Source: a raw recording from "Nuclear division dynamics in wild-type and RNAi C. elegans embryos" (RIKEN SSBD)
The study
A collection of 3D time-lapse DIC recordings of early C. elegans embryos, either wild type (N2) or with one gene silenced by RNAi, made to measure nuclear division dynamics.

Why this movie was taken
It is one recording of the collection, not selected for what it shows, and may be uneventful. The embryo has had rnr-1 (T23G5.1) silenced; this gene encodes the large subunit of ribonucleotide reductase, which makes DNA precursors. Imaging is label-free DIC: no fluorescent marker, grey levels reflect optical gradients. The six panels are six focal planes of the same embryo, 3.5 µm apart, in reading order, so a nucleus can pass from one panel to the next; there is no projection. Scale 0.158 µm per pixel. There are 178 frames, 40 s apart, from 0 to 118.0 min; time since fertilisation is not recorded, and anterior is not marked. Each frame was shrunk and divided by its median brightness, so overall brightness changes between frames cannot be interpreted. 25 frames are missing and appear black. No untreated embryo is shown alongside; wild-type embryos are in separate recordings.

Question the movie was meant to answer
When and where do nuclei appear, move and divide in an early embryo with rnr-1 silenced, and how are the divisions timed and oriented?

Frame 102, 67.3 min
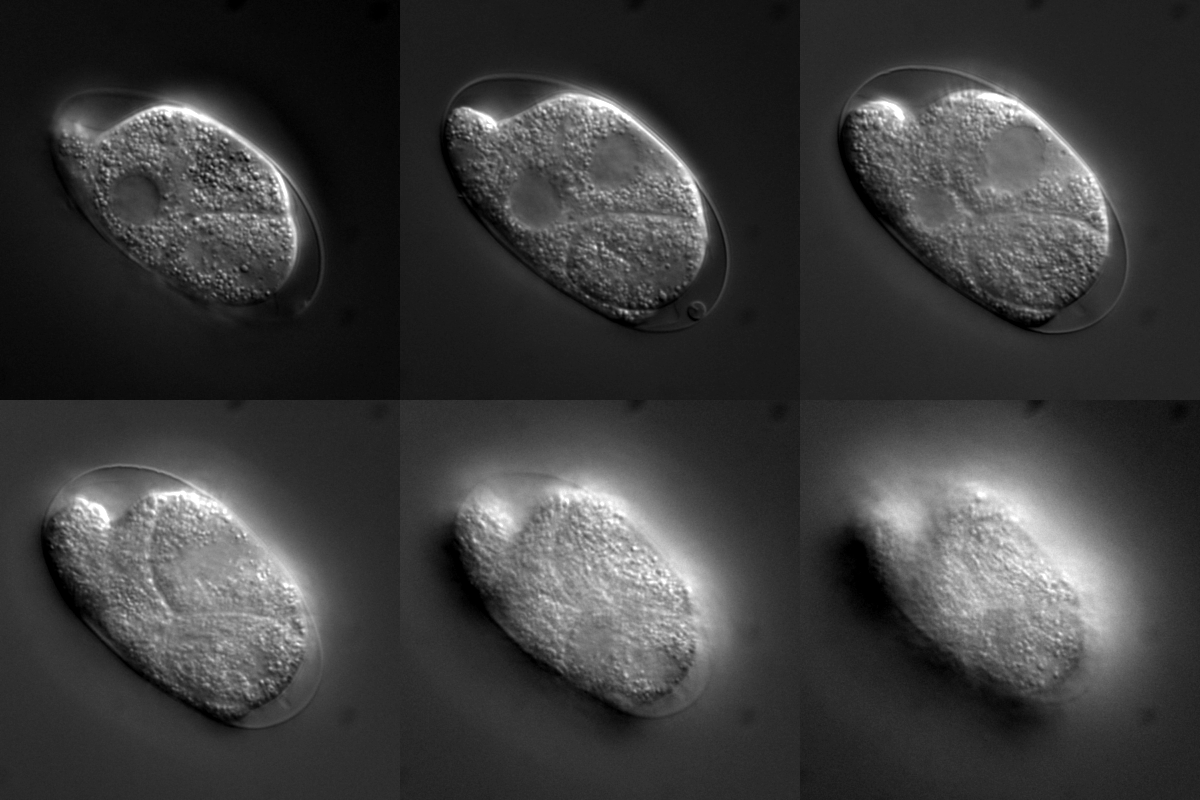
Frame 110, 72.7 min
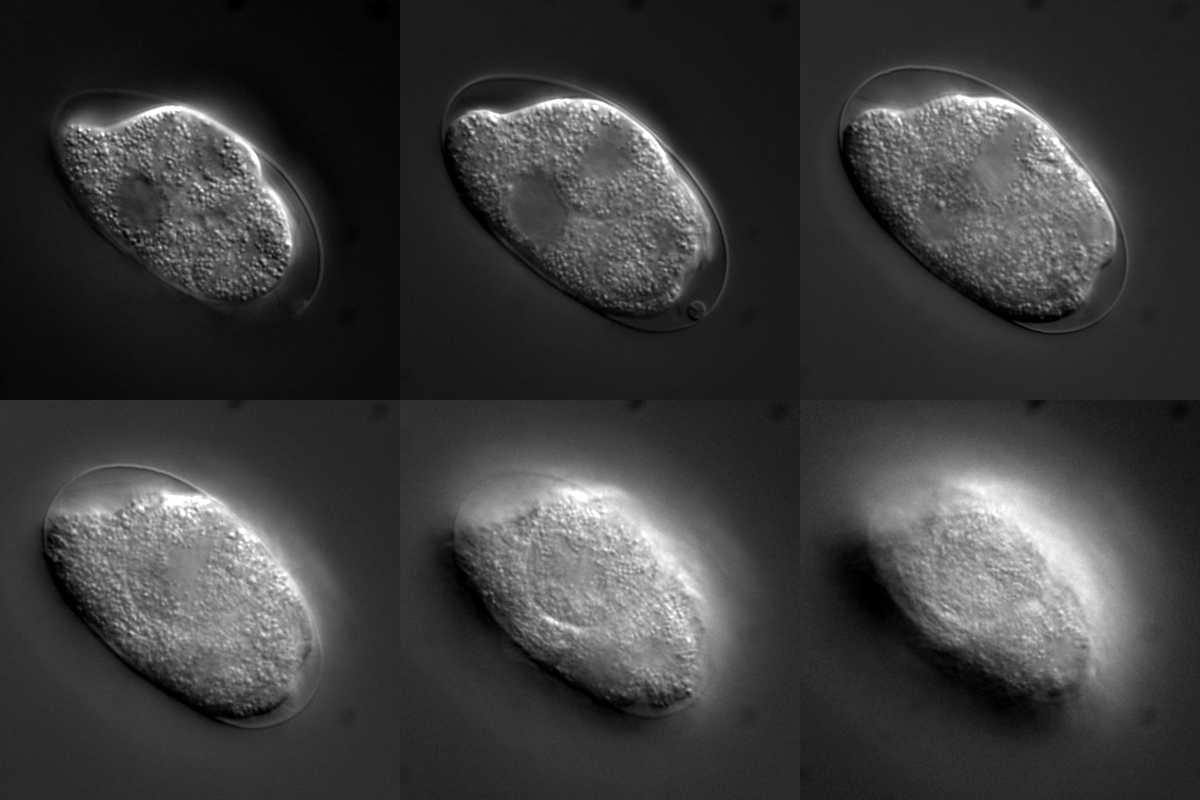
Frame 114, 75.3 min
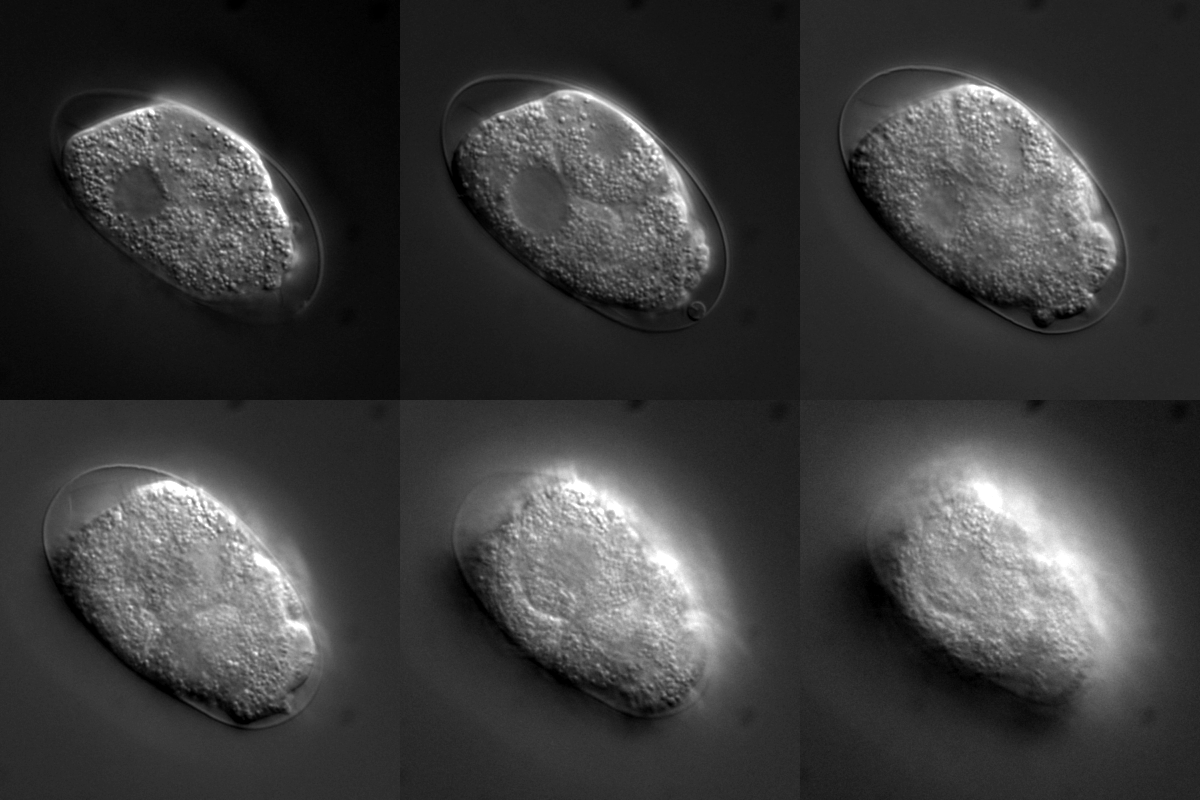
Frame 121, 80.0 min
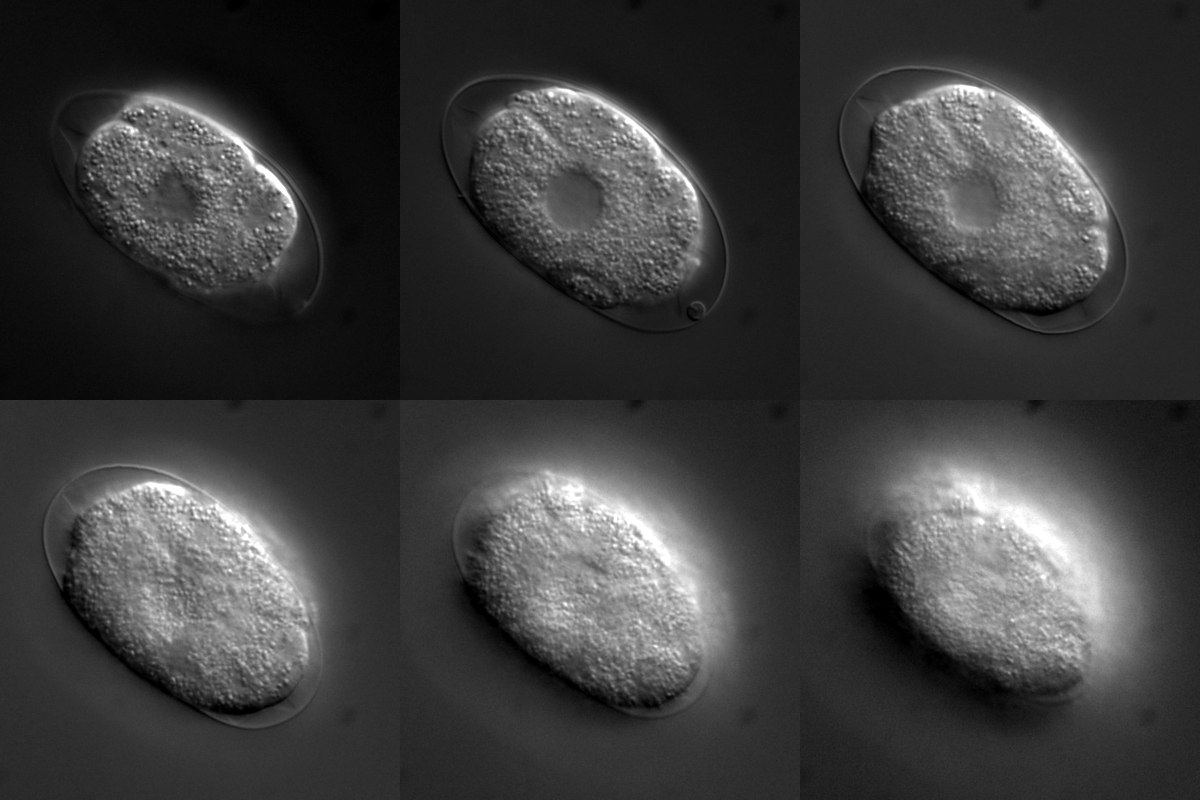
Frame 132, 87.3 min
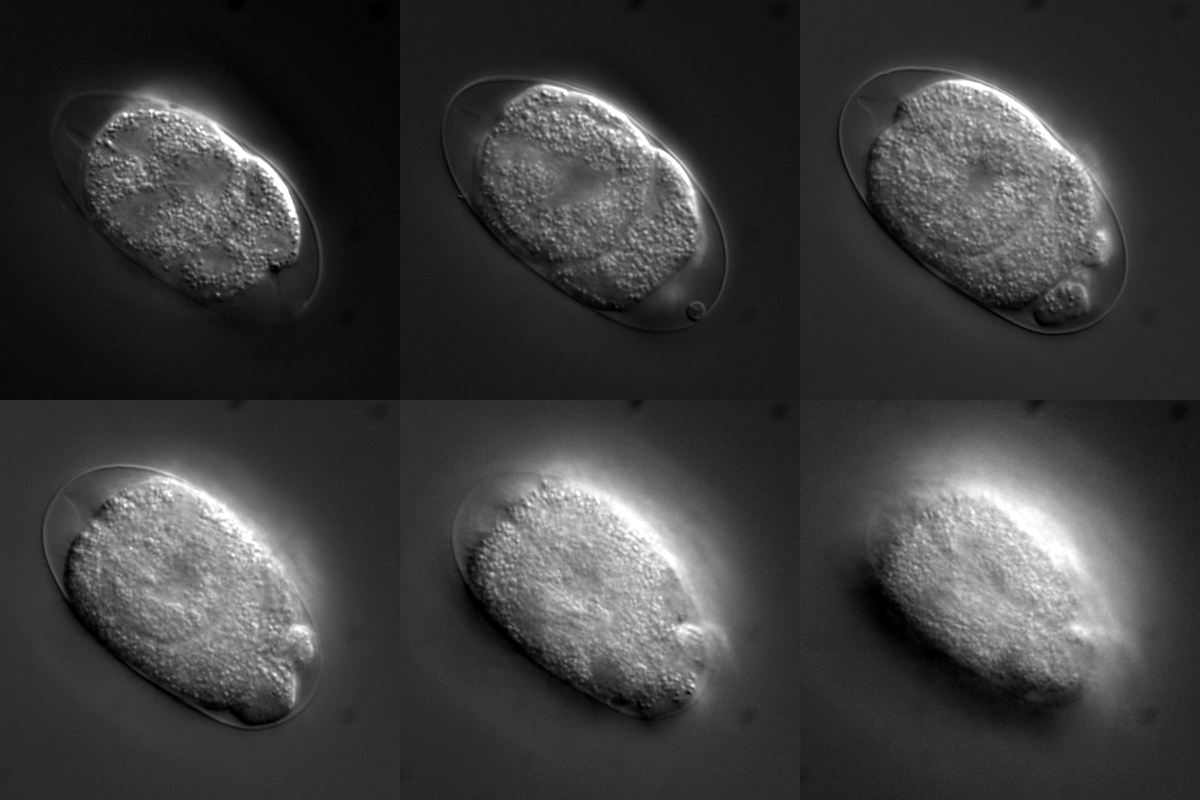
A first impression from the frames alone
A cell with no clear nucleus contracts its cortex again and again, about every 11–15 min. Seen: ABa's anterior surface becomes ragged or notched from about 61, 72, 87, 102 and 114 min, smoothing between, with no lasting daughter until possibly a small lobe at the end. Known: chromosome-free embryos keep cycling their centrosomes while failing cytokinesis (PMC10627822). Inference: a free-running cytoplasmic cycle continues close to the early embryonic tempo because no replicating nucleus restrains it. About five beats in one bounded cell would give a readout of the bare oscillator.

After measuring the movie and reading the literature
Cell without a visible nucleus contracts repeatedly
In one worm embryo short of DNA building blocks, the front cell, which shows no clear nucleus, buckled and smoothed its surface four times, at intervals lengthening from about 12 to 17 minutes, as if it kept trying to divide.

Four contraction episodes of the front cell are seen in one rnr-1 embryo. Their cause is untested: there is no DNA, centrosome or myosin marker, and no second rnr-1 recording. The first reader claimed about five beats every 11-15 minutes; I count four, with intervals of about 12, 14 and 17 minutes.

The right end is anterior. The first division looks like a cut: AB and P1 separate near 30 min, yet no nucleus re-forms in the centre of either between 31 and 42 min. Both cleave anyway, and nuclei then appear beside the old interface, in ABp and EMS. ABa shows pale zones without a rim. I infer that it received little or no DNA, but my nucleus detector does not settle this, because in plane 1 those zones score close to real nuclei. rnr-1 was among the genes picked for a first-cycle cut phenotype (PMC4521082).

ABa's front surface deforms from about 60, 72, 86 and 103 min and is smoother between. I shuffled 41 crops, hid their times, scored them and decoded: top score in 13 of 18 beat frames and 0 of 17 quiet frames. I had already seen the movie, so the scoring was not fully blind. The third gap was weak, and the surface never smoothed after the fourth beat; the supposed fifth is a persisting lobe.

Automated measures do not establish a rhythm. Anterior motion fitted 18.75 min at p=0.019, about 0.06 after three regions, and missed beat 1. Two wild types gave 15-16 min, not significant, so dividing cells produce a similar time scale. My outline measures followed the eggshell and failed.

The images are single focal planes without projection. Plane averaging was used only for motion. Missing frames blur onsets by 1-2 minutes but cannot create lobes seen in consecutive frames and several planes beside a fixed shell and polar body.

The best explanation is a continuing cytoplasmic cycle with failed cytokinesis. That is known in kind: chromosome-free C. elegans embryos duplicate centrosomes periodically while failing to divide (PMC10627822). Left as new is the contraction timing of one apparently anucleate cell beside nucleated neighbours. Even that is narrow: only the first of four onsets clearly precedes neighbour nuclear breakdown. The second coincides with ABp's and the third with EMS's, so neighbours may contribute, and ABa's border is uncertain after 80 min.

Histone, centrosome and membrane markers in several rnr-1 embryos, scored by someone who has not seen them, would decide it.

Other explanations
1. ABp and its daughters pull on or overlie the anterior surface. For: ABp nuclear outline lost at about 73 min, lobes at 90-93 min reach the ABp side. Against: beat 1 occurs with ABp's nucleus intact, and lobes lie at the ABa tip. 0.2 as sole cause of beats 2-4; a contribution is likely.
2. ABa holds a small or cut nucleus and divides abnormally. For: plane-1 pale zones (0.19-0.31). Against: no rim, no swelling like ABp/EMS. 0.25.
3. Sick-embryo blebbing. For: the weak third gap (0,1,1,1,0), an end state that never smooths, lengthening intervals. Against: 0 of 17 quiet frames scored top, against 13 of 18 in beats. 0.15.
4. Imaging artefact. Against: lobes in several planes over consecutive frames, fixed shell and polar body. Below 0.03.
(1-4 are not exclusive, so they need not sum with the main reading.)

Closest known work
Nearest: PMC10627822 (passages opened). Genetically enucleated C. elegans embryos; centrosomes duplicate periodically while cytokinesis fails for several cycles. Same: chromosome-independent cycling with failed cytokinesis. Different: undivided embryos with fluorescent markers; cortical contraction timing not treated in the passages read. It cites Schierenberg & Wood 1985 (laser enucleation), not opened. Left as new: only the timing of four surface contractions in one apparently anucleate ABa beside nucleated cells.
PMC4521082 (passages opened): rnr-1 among replication factors chosen for a first-cycle cut phenotype, and delaying nuclear envelope breakdown. Same gene and route; passages read do not follow ABa.
PMC5058509 (passages opened): UV-C timing in AB, P1, ABa, ABp, EMS, P2; ABa and ABp synchronous. No hits for anucleate cells.
PMC8982894 (abstract only): periodic cortical waves in mouse embryos; different system.

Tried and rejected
Outline segmentation with concavity, polar roughness and curvature: failed visual checks and did not track the beats. Arc kymographs: no clean beat times. Single-period motion fit: marginal after correcting for three regions, and wild types give similar but non-significant periods, so dropped as evidence for a clock. Posterior end: P2/EMS furrow at 48-53 and again 64-68 min with the EMS nucleus intact, later events too ambiguous for a second clock. Searches for contracting anucleate blastomeres after rnr-1 loss found none.

